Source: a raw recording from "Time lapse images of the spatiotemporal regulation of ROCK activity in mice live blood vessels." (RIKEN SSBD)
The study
Subcutaneous arterioles of living mice were imaged by two-photon microscopy before and after focal laser ablation. The collection compares sensors (ROCK, ERK, PKA, calcium) and treatments (fasudil, hexamethonium, atropine, PBS).

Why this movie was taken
It is one of several control-group recordings with the FRET biosensor for Rho kinase (ROCK), excited at 840 nm. Top: total sensor fluorescence (grey; structure, not activity). Bottom: FRET/CFP ratio over its baseline median, blue 0.8, green 1.05, red 1.3 (higher = more ROCK activity), dimmed where signal is weak, grey where a detector saturated. Channel identities are inferred. One optical plane, 145 x 36 µm, 0.284 µm/pixel; 37 frames, 5.01 s apart, 0 to 180 s. Frames 1-10 are baseline; 11-12 are black (no images). Ablation is inferred to fall in this pause, exact moment unrecorded; imaging resumes at frame 13 (60 s). Saved target spot, presumably the ablation site: 33% across, 15% down. The sensor is not specific to smooth muscle. Ratios are uncalibrated, can drift, and are unreliable in burned tissue and flowing blood. Smoothed; no motion or focus correction, so shifts of focus or stage can mimic change.

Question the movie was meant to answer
Do the ROCK sensor ratio and the vessel's structure differ before and after ablation, and if so, where and when?

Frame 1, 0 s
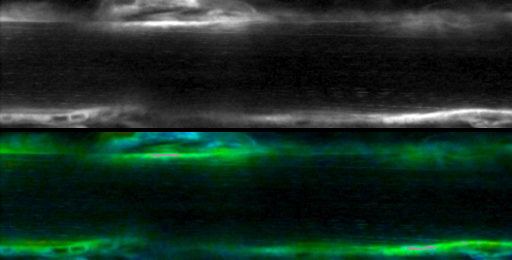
A living arteriole runs lengthwise through this optical plane, its two walls enclosing a lumen roughly 25 µm wide. Endothelium normally lines such a vessel, with smooth muscle wrapped around it and connective tissue and nerves outside. Smooth muscle sets the calibre: calcium activates myosin light-chain kinase, while ROCK, downstream of RhoA, restrains myosin phosphatase, so contraction is sustained for a given calcium level. Because the sensor is not specific to muscle, I cannot assign every labelled strip to a cell type. The small dark ovals in the lower wall are probably sensor-poor nuclei or cells cut in cross-section.

The experiment asks whether focal laser injury raises ROCK activity and narrows or deforms the vessel, locally or further along. The saved target lies on the brightly labelled stretch of upper wall, beneath a mound of folded tissue.

For now the vessel is uninjured and open. Both walls are continuous and well separated, and faint streaks along the lumen suggest moving blood. The wall's ratio lies mostly near its baseline median, somewhat lower in parts of the overlying tissue; these differences need not mean unequal ROCK activity. Saturated stretches, including one near the target, cannot be read. The remaining baseline frames will show how much ratio and calibre fluctuate on their own.

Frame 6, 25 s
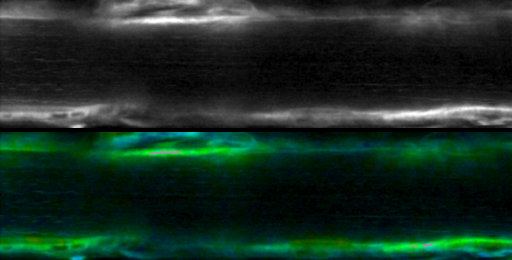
The arteriole holds a steady calibre through these 25 s, with no sustained constriction, dilation or wave of ROCK activation. Arterioles generally keep a partly contracted resting tone, with some basal ROCK activity restraining myosin phosphatase; a constant width fits such a balance, though this movie does not measure tone.

Both walls move slightly the same way, by under 1 µm, and a bright scrap of tissue enters at the outer edge of the lower wall. The vessel and its surroundings are therefore probably shifting together, from breathing, pulse or stage drift, rather than the muscle shortening. Middle parts of the lower wall rise slightly in ratio and fall back between frames, so I read this as fluctuation, not signalling. The lumen's streaks change in every frame, supporting continued blood flow. After injury, a convincing response must exceed this wobble and persist.

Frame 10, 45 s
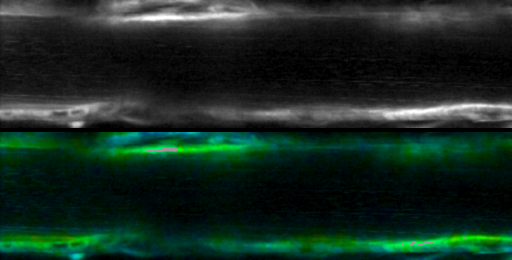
The arteriole reaches the end of its baseline still open and stable, with no constriction or sustained rise in ROCK ratio. Its two walls settle back slightly by 35 s, then move together by just over 1 µm at 40 s, ending about 1.4 µm from where they began, while the calibre stays within about half a micrometre. More of the tissue outside the lower wall comes into view. Contracting muscle would draw opposite walls toward each other, so the whole vessel is probably being carried by breathing or slow drift. The lower wall's bright band also changes outline slightly as it shifts, which may be a small change of focus rather than remodelling.

The ratio along both walls stays near baseline, its small patches of rise and fall no larger than before. The target stretch of upper wall is intact, though its saturated core remains unreadable. Changing streaks, some broken into dashes, still fit blood cells passing through the lumen.

This is the last image before the pause, so it is the closest reference for judging injury: opposing wall movement or a lasting ratio change would be new.

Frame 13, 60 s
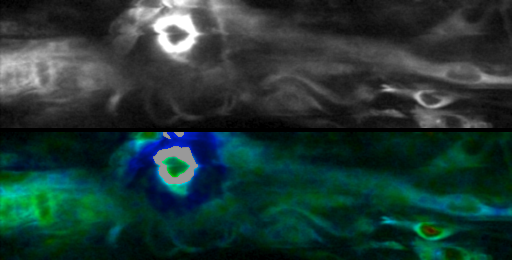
The arteriole has probably clamped down hard during the pause. Its open lumen and flow streaks are gone, and to the left of the injury labelled tissue with dark crosswise gaps fills a band only about 16 µm wide, narrower than the 22-25 µm baseline lumen alone. This fits circular muscle drawn inward and seen face-on. In other control recordings of this experiment the lumen also closes or nearly closes by the first image after the pause, usually with neighbouring landmarks still in view, which favours constriction. Here curved fibres and cell bodies absent before appear to the right, so the plane also cuts different tissue, and a grazing cut could exaggerate the narrowing. Stopped flow is not shown.

The wall is severely injured close to the saved target: an intense ring about 12 µm across with a dimmer core replaces the smooth bright wall, centred about 4 µm further in toward the former lumen. It is probably a burn or small cavity rimmed by heat-altered, autofluorescent tissue. The ring is saturated, and the low-ratio halo around it may be stray burn light or damaged sensor, so neither shows ROCK switching off.

Intact-looking tissue shows no widespread ratio rise at this moment. One right-hand cell is high at its centre, but it has no baseline here.

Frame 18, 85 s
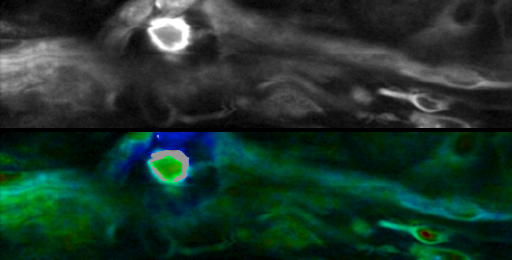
The arteriole probably stays tightly constricted over these 25 s: no lumen or flow streaks return, and the muscle band left of the burn holds a width of 16-17 µm, neither narrowing further nor relaxing. Within it the crosswise gaps give way to lengthwise streaks by 80-85 s, while a cell's dark centre sharpens at the far upper right. Muscle cannot re-orient that fast, so the plane is also shifting slightly through the tissue layers, and the exact calibre cannot be read.

The ROCK ratio rises modestly on both sides of the burn, by about 3% across the field since 60 s and more than half of that by 70 s. The muscle band shares in it, while tissue far from the vessel at the upper right hardly changes, so a uniform detector drift is less likely. Early ROCK activation would fit a vessel holding its contraction, and a similar small rise follows injury in other control recordings. Fading burn glare and focus could contribute, and no wave spreads outward. The right-hand cell's centre stays high.

The injury site settles within about 10 s: between 60 and 70 s the burn's dim core widens and fills with signal as the saturated rim thins, and then it changes little. A laser-made cavity may be refilling with fluid or fluorescent debris, though a different slice through a hollow shell would look similar. The low-ratio halo beneath it weakens while the one above persists, probably an optical aftermath rather than ROCK recovering.

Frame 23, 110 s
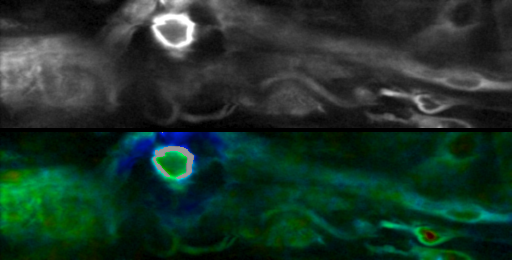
The arteriole may be starting to relax: the muscle band left of the burn, about 16 µm wide at 85-90 s, broadens to about 19 µm by 105-110 s as both its edges move outward. Opposite edges parting is what a dilating vessel would do and what the shared baseline wobble did not do, although a cut nearer the vessel's axis would also look wider. No lumen or flow streaks reappear. The lengthwise streaks give way again to mottled, partly crosswise texture from 90 s, and to the right a curved fibre becomes traceable further along, so some movement through focus continues.

The modest rise in ROCK ratio levels off near 100 s, about 4% above its 60 s value across the field and present both in the muscle band and right of the burn. It could be a weak, widespread ROCK response, but it is small enough for focus and fading burn light to matter, and no wave leaves the burn. The right-hand cell's high centre persists, and the upper-right cell's dim centre also reads high. Both are probably sensor-poor nuclei where background skews the ratio; similar centres read high before injury in other recordings, so I would not treat that cell as injury-induced ROCK activation.

The burn stays about the same size, its rim shifting by 1-2 µm and changing outline, while its core clearly dims by 110 s. That fits stiff, heat-altered debris carried by moving tissue, with no visible closing of the wound.

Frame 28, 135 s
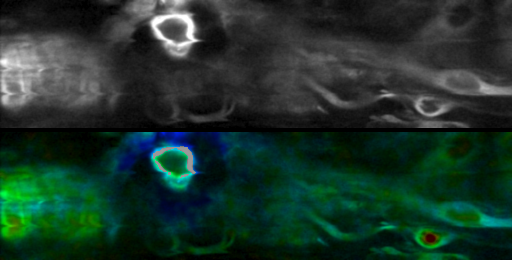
The arteriole's circular muscle comes into clearer view to the left of the burn: mottled tissue gives way to a ladder of crosswise bands between 115 and 130 s. Muscle cells wrapped around the vessel would look like this when cut near the wall's surface, which supports the 60 s reading. The labelled band holds about 20 µm, clearly wider than its 16-17 µm in the first 30 s after the pause. The vessel is therefore not narrowing further, and the gain fits partial relaxation, although this is not lumen calibre and a deeper cut could add to it.

A lower-ratio strip with fine lengthwise streaks appears along the middle of the ladder, most clearly at 125-130 s. It may be endothelium, another layer just beneath the muscle, or the first edge of a lumen; its arrival with the new texture argues against ROCK falling there. The muscle's own ratio holds, while tissue right of the burn eases slightly below its level at 100 s.

In several frames from 115 s the bands kink along shared scan lines and the burn's rim is drawn into a spike, probably as breathing or pulse jolts the tissue mid-scan. Such jolts may explain some earlier rim changes. The curved fibre's arch fades at 135 s, consistent with a focus shift. The burn persists, and no ROCK wave spreads from it.

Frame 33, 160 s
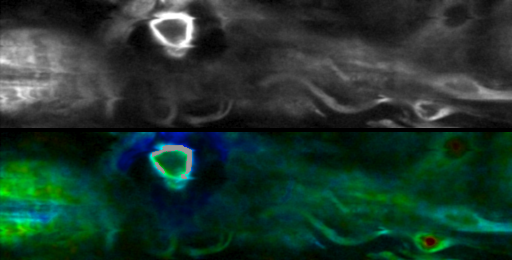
The arteriole left of the burn probably begins to reopen. Between 145 and 155 s the ladder of circular muscle parts along its middle, and a dimmer, low-ratio strip roughly 5 µm wide, with lengthwise streaks, lies between two brighter flanks. The whole band widens with it, from about 20 µm at 140 s to about 24 µm at 155 s, both edges moving outward. By 160 s it is back to about 22 µm and the strip has partly closed, so movement of the vessel's axis into and out of the plane adds to any dilation.

Tissue around the vessel supports expansion: since shortly after the pause, the high-centred cell beyond the lower edge has moved outward by about 3 µm, while the burn on the opposite side has moved 1-2 µm the other way. A stage shift within the plane would carry both the same way. The strip is best read as inner wall or a narrow blood-filled lumen; flow is not shown. In other control recordings the closed lumen reopens along its axis within one to two minutes. Its low ratio probably marks a different layer or blood, not ROCK falling.

Right of the burn, a short fibre sharpens by 155 s and fades by 160 s as the curved fibre's arch returns; a small ratio rise accompanies it, favouring focus over signalling. The burn keeps its size, and no ROCK wave leaves it.

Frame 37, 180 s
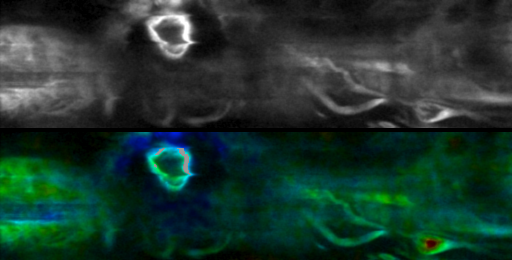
The arteriole left of the burn remains partly relaxed but not restored: its band stays about 20-24 µm wide, well above the 16-17 µm just after the pause, yet no baseline-width lumen returns. The ladder of circular muscle regains its crosswise bands at 165-170 s, then parts again by 180 s around a dark, low-ratio lengthwise strip about 5 µm wide. Muscle could not rearrange and revert so fast, so the vessel is probably also moving back and forth through the focal plane, and the strip remains either inner wall or a narrow lumen.

Right of the burn, a kinked fibre and a row of bright patches stand out from 165 s. An expanding vessel could be pressing new tissue into the plane there, as focus drift also could. The patches' slightly raised ratio arrives with them, so it is not clear signalling. By 180 s the upper-right cell's dim centre has faded while the burn's rim loses saturation and its lower lobe sharpens, fitting refocusing over healing.

The movie ends with lasting focal damage and no ROCK wave. The field's ratio has eased about 2% from its high near 100 s, though the muscle flanks hold. Constriction followed by slow, partial relaxation is the likeliest account; ROCK activation is possible but small, and stopped flow remains unproven.

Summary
An arteriole's calibre is set by circular smooth muscle. Calcium drives contraction through myosin light-chain kinase, and ROCK sustains it by restraining myosin phosphatase. From 0 to 45 s the vessel stayed open, with a lumen of 22-25 µm, intact walls and changing streaks that fit blood flow. Its walls shifted together by up to about 1.4 µm without changing calibre, and the sensor ratio only fluctuated locally.

By 60 s, after the unrecorded ablation, an intense ring about 12 µm across, probably burned tissue, lay about 4 µm inward of the target, and the open lumen was gone. Left of the burn the vessel had become a muscle-filled band only 16-17 µm wide, probably because it constricted. The band held that width until about 90 s, then widened to about 20 µm by 115 s and to 24 µm briefly at 155 s. Circular muscle appeared as crosswise bands by 130 s, parted around a dim lengthwise strip by 155 s, re-formed at 165-170 s and parted again by 180 s. The slow widening fits partial relaxation; the quick reversals fit tissue moving through focus. No ROCK wave left the burn.

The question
Structure clearly differs: the walls and lumen at 45 s are replaced at 60 s by a persistent burn near the target, a narrow closed band to its left and different tissue to its right. Constriction with slow, incomplete recovery is the likeliest cause. Both edges of the band later part, tissue on opposite sides moves apart, and other control recordings of this experiment show the lumen shutting by the first image after injury and reopening over one to two minutes. A changed plane contributes, so calibre is not measured exactly.

The ratio also differs in time. Across the field it starts slightly below baseline at 60 s, rises about 4% on both sides of the burn by about 100 s and then eases about 2% by 180 s, although the muscle flanks hold. Comparable rises follow injury in other control recordings, so a weak, widespread ROCK response is plausible. It is not proven, because the baseline tissue is never recovered and fading burn light or focus could produce changes this small. Around the burn the low ratio is unreliable. One control recording also cannot establish reproducibility.

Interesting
First, at 155 and 180 s thick muscle flanks enclose a strip only about 5 µm wide. I think this is a constricted arteriole beginning to reopen, whose wall is thick because its lumen is narrow, with moderate confidence; an off-axis cut through a wider vessel is the alternative. Rapid z-stacks with a plasma dye would measure true calibre, and line scans would test flow.

Second, one cell right of the burn keeps a high-ratio centre from 60 to 180 s. A sensor-poor nucleus with skewed background is likelier than strong ROCK activity, with moderate confidence, since some cell centres read high before injury in other recordings. A nuclear dye, a non-responsive sensor and imaging the same cell before injury would separate these.

Third, the burn remains a bright shell around a dimmer core, with a low-ratio zone nearby. It may be a cavity rimmed by heat-altered protein, with bleached or damaged sensor around it; confidence is moderate for the burn, low for the zone's cause. Spectral imaging, sensor-free mice and a cell-death dye would test this.

